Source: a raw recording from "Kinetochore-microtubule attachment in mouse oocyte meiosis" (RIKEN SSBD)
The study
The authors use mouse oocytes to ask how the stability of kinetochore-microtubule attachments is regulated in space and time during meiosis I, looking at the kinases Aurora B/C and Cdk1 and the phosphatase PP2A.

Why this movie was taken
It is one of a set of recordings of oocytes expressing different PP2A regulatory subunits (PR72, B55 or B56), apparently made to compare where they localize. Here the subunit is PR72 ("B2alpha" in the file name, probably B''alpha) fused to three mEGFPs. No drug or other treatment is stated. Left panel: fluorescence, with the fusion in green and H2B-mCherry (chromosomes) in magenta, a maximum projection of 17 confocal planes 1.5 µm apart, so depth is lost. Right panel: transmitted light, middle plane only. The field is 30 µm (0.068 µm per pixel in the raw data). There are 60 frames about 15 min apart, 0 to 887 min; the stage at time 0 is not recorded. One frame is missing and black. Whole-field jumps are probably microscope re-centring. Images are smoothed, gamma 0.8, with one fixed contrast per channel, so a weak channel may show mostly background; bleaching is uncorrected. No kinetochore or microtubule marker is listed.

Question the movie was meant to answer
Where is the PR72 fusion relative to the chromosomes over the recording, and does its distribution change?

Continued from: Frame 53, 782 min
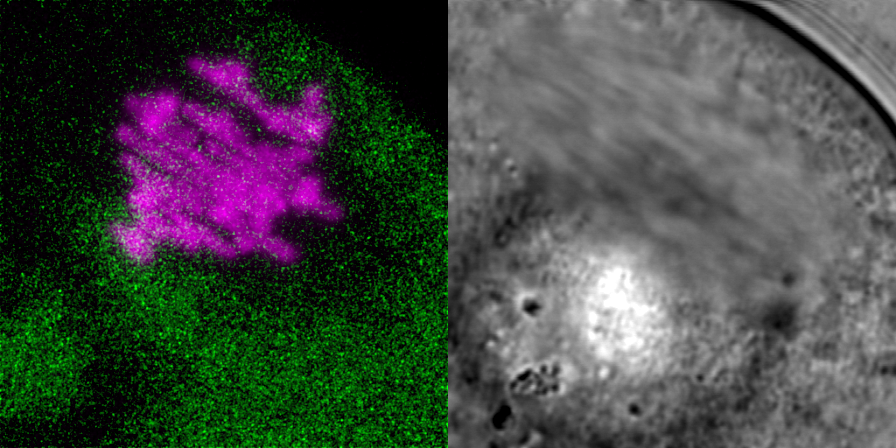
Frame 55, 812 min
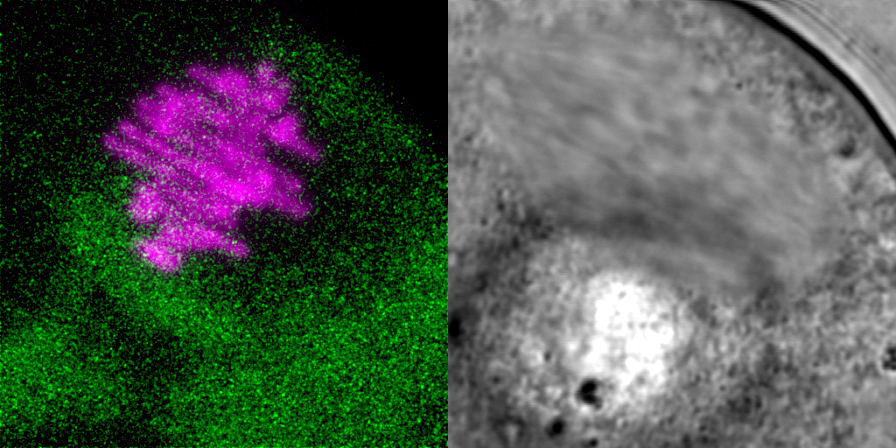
The oocyte is still in a metaphase I-like state about 12.5 h after envelope breakdown, and its rotation has slowed sharply. Striations and bivalent rods turn only about 10° over 30 min, to roughly 160°, and the droplet moves round by a similar small angle. The cortex barely shifts, though the vacuoles beside the droplet still drift, so some local cytoplasmic movement continues.

The bivalents keep adjusting within the steadier spindle. The long row beside the cortex shortens and rejoins its neighbours, its gap narrowing at 797 min and mostly closing by 812 min, which supports loosely aligned bivalents rather than departing homologues. Rods still bridge the equator, and the set lengthens to about 17 µm along the axis at 797 min before shortening to about 14 µm, so tension persists without a tight plate or anaphase. A new gap beside the group nearest the droplet again lies roughly along the axis.

PR72 remains cytoplasmic, with a denser rim between chromosomes and droplet, probably squeezed cytoplasm. Specks over chromosomes are somewhat denser, but diffuse and unpaired, and the neighbouring cytoplasm brightens as well, so recruitment remains unsupported.

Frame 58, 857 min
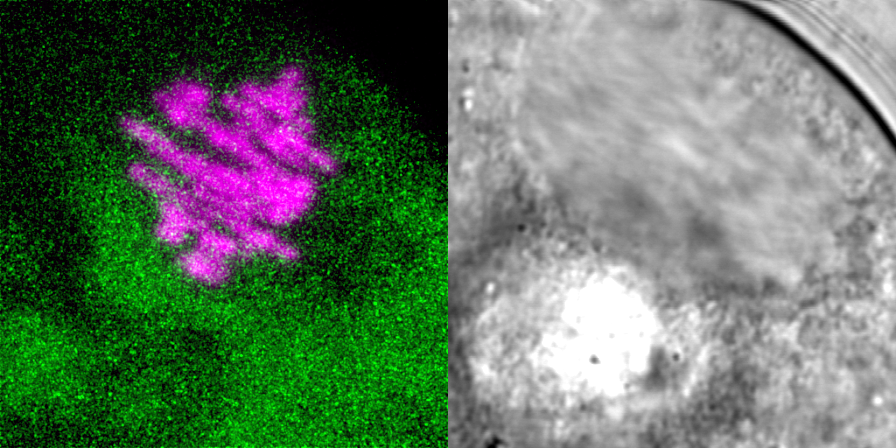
The oocyte is still in a metaphase I-like state more than 13 h after envelope breakdown, which is late for mouse oocytes. Three other oocytes with the same construct, imaged the same way, had separated their homologues by about 7.5 h, so neither the fusion nor the imaging by itself has to block division. Delayed checkpoint release is likely, but damage or a higher dose of construct in this oocyte could contribute. The spindle remains a well-bounded, striated barrel beside the cortex and has swung back only slightly, by about 10°.

The bivalents keep shifting individually. At 827 min a chromosome group stretches toward one pole and gaps open around it; by 842 min these gaps have largely closed and a long rod projects nearby. By 857 min several parallel rods are distinct, but the gaps mainly follow the spindle axis and the set still spans about 14–15 µm, with chromosomes across the equator. This reversal fits changing pulls on still-joined homologues, not anaphase.

PR72 brightens by 857 min over the chromosomes, but also in the cytoplasm and dimmer spindle region, probably through a focus or depth change. It forms no paired foci, so selective recruitment remains unsupported.

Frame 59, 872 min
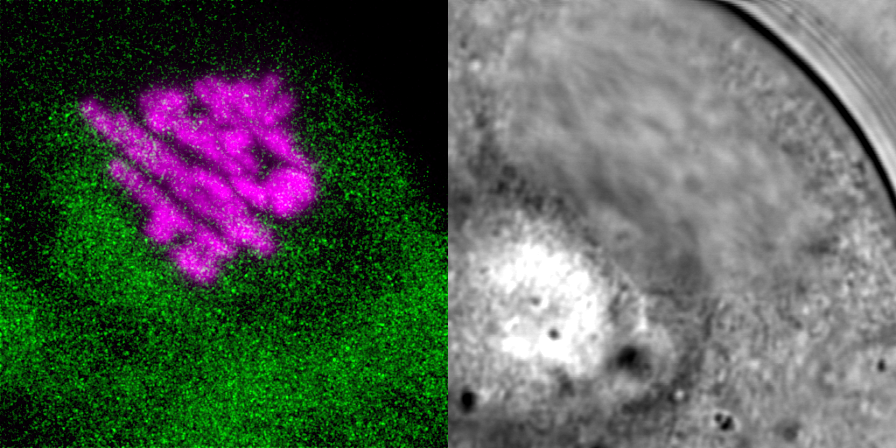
The oocyte remains in a metaphase I-like state about 13.5 h after envelope breakdown, and its bivalents are still being pulled unevenly. On the side facing the droplet they form long parallel rows, probably overlapping or end-to-end bivalents, one running about 15–16 µm along the spindle axis. Toward the opposite pole, tips that projected at 857 min have drawn back. A small opening appears among the cortical-side chromosomes, but chromosomes surround it and others still cross the equator, so it is not homologue separation.

The bivalents and droplet swing back together by roughly 10°, opposite to the earlier rotation. This again fits the oocyte or its bulk cytoplasm turning with the spindle, although the droplet's changed appearance shows that focus moved too.

PR72 signal over the chromosomes falls and is now mainly along rods bordering bright cytoplasm. This supports a focus or depth effect at 857 min; still no paired foci appear, and the spindle region remains depleted.

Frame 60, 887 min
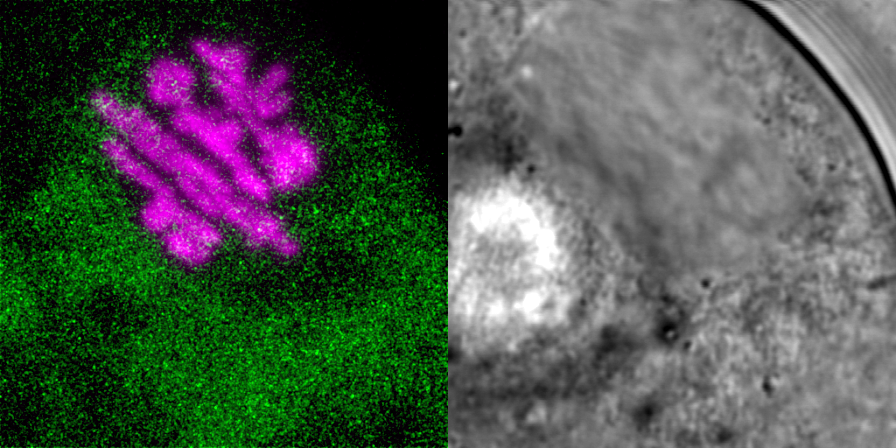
The recording ends with the oocyte still in a metaphase I-like state, about 14 h after envelope breakdown, without anaphase or polar body extrusion in view. Its bivalents remain under uneven tension. The cortical-side mass loosens into a rounded body, branched rods and a compact clump, and the small opening seen at 872 min is no longer enclosed. Some may be bivalents turned end-on or tilted in depth. The droplet-side rows persist, the longest now about 17 µm, and rods still cross the equator, so this is rearrangement rather than homologue separation. The striated spindle swings back by a further 10° or so, and the droplet moves round the chromosomes in the same direction, so spindle and cytoplasm are still turning together.

PR72 over the chromosomes does not rise: it stays at its 872 min level, clearly below the cytoplasm beside them, and no paired foci form. Overall, PR72 changes from nuclear exclusion to a cytoplasmic, spindle-depleted distribution, without convincing chromosomal recruitment. Weak or transient kinetochore binding cannot be ruled out, and anaphase localisation remains untested in this oocyte.

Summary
A mouse oocyte resumes meiosis by dismantling its nucleus, condensing its bivalents and building a spindle that should pull homologues toward opposite poles. This oocyte began in prophase I arrest, with PR72 largely outside the nucleus. Its envelope broke down between 45 and 60 min, probably as Cdk1 activity rose, and PR72 entered the former nuclear space. The compact chromosome mass opened into an arc by 105 min and dispersed into separating bivalents by 165 min. By 241–271 min the bivalents lay parallel to emerging striations, probably microtubule bundles of a bipolar spindle. They narrowed to a band about 8–11 µm deep by 601–661 min, but individual bivalents kept shifting, and late in the recording the set again spanned about 14–17 µm. The spindle turned slowly to about 50° by 601 min, then by roughly another 90° from 690 to 782 min as the surrounding cytoplasm turned with it, and swung partly back by 887 min. No anaphase or polar body appeared by then, about 14 h after envelope breakdown, whereas three other oocytes with the same construct separated their homologues within about 7.5 h.

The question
The movie answers this partly. The main change in PR72 distribution is clear: it is largely excluded from the nucleus at 0 min, then spreads into that space at 60 min. From about 210 min it is mainly cytoplasmic and dimmer in the organelle-poor spindle region, as at 271 and 782 min. Signal over chromosomes rises at 661 and 857 min, but nearby cytoplasm brightens too. From early prometaphase to the end, PR72 over the chromosomes stays below the cytoplasm or spindle immediately beside them, and no lasting foci form. A B56 recording from the same study, treated the same way, shows signal over chromosomes mostly equal to or slightly above its surroundings, with extra spots late in meiosis I. I therefore see no convincing chromosomal or kinetochore recruitment of PR72. Foci about as bright as the local background should have been noticed; weaker or transient ones would be lost in the noise, and no kinetochore marker is present. Anaphase localisation is untested in this oocyte.

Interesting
1. Bivalents stay stretched and imperfectly aligned, without anaphase by 887 min, although sibling oocytes with the same fusion and imaging divided. The delay is therefore particular to this oocyte; its cause is unknown. Unstable attachments may sustain checkpoint signalling, or damage may do so: in mouse oocytes DNA damage can hold meiosis I through the checkpoint without loss of microtubule attachment or bivalent tension (PMC5665484). A higher dose of construct is also possible. Image Mad2 with kinetochores, stain for DNA damage, test cold-stable microtubules, inhibit Mps1, and relate expression level to division time.

2. From about 707 min the droplet moves round the chromosomes through nearly the same angle as the spindle, and both swing back together by 887 min. Rotation of the whole oocyte or cytoplasmic flow is therefore likely for this late turn; whether the slower turn before 690 min had the same cause is less clear. The chromosomes also come closer to the visible cortex between about 680 and 770 min. Track the zona, cortex and cytoplasmic particles at low magnification, with and without actin inhibition.

3. PR72 is depleted from the spindle region, which might limit phosphatase access there. Organelle-associated PR72 or simple crowding could also explain it, and the B55 fusion shows a similar dim zone. I am moderately confident in the depletion, not its function. Compare free 3mEGFP, single optical sections with tubulin and organelle markers, and endogenous PR72 staining.

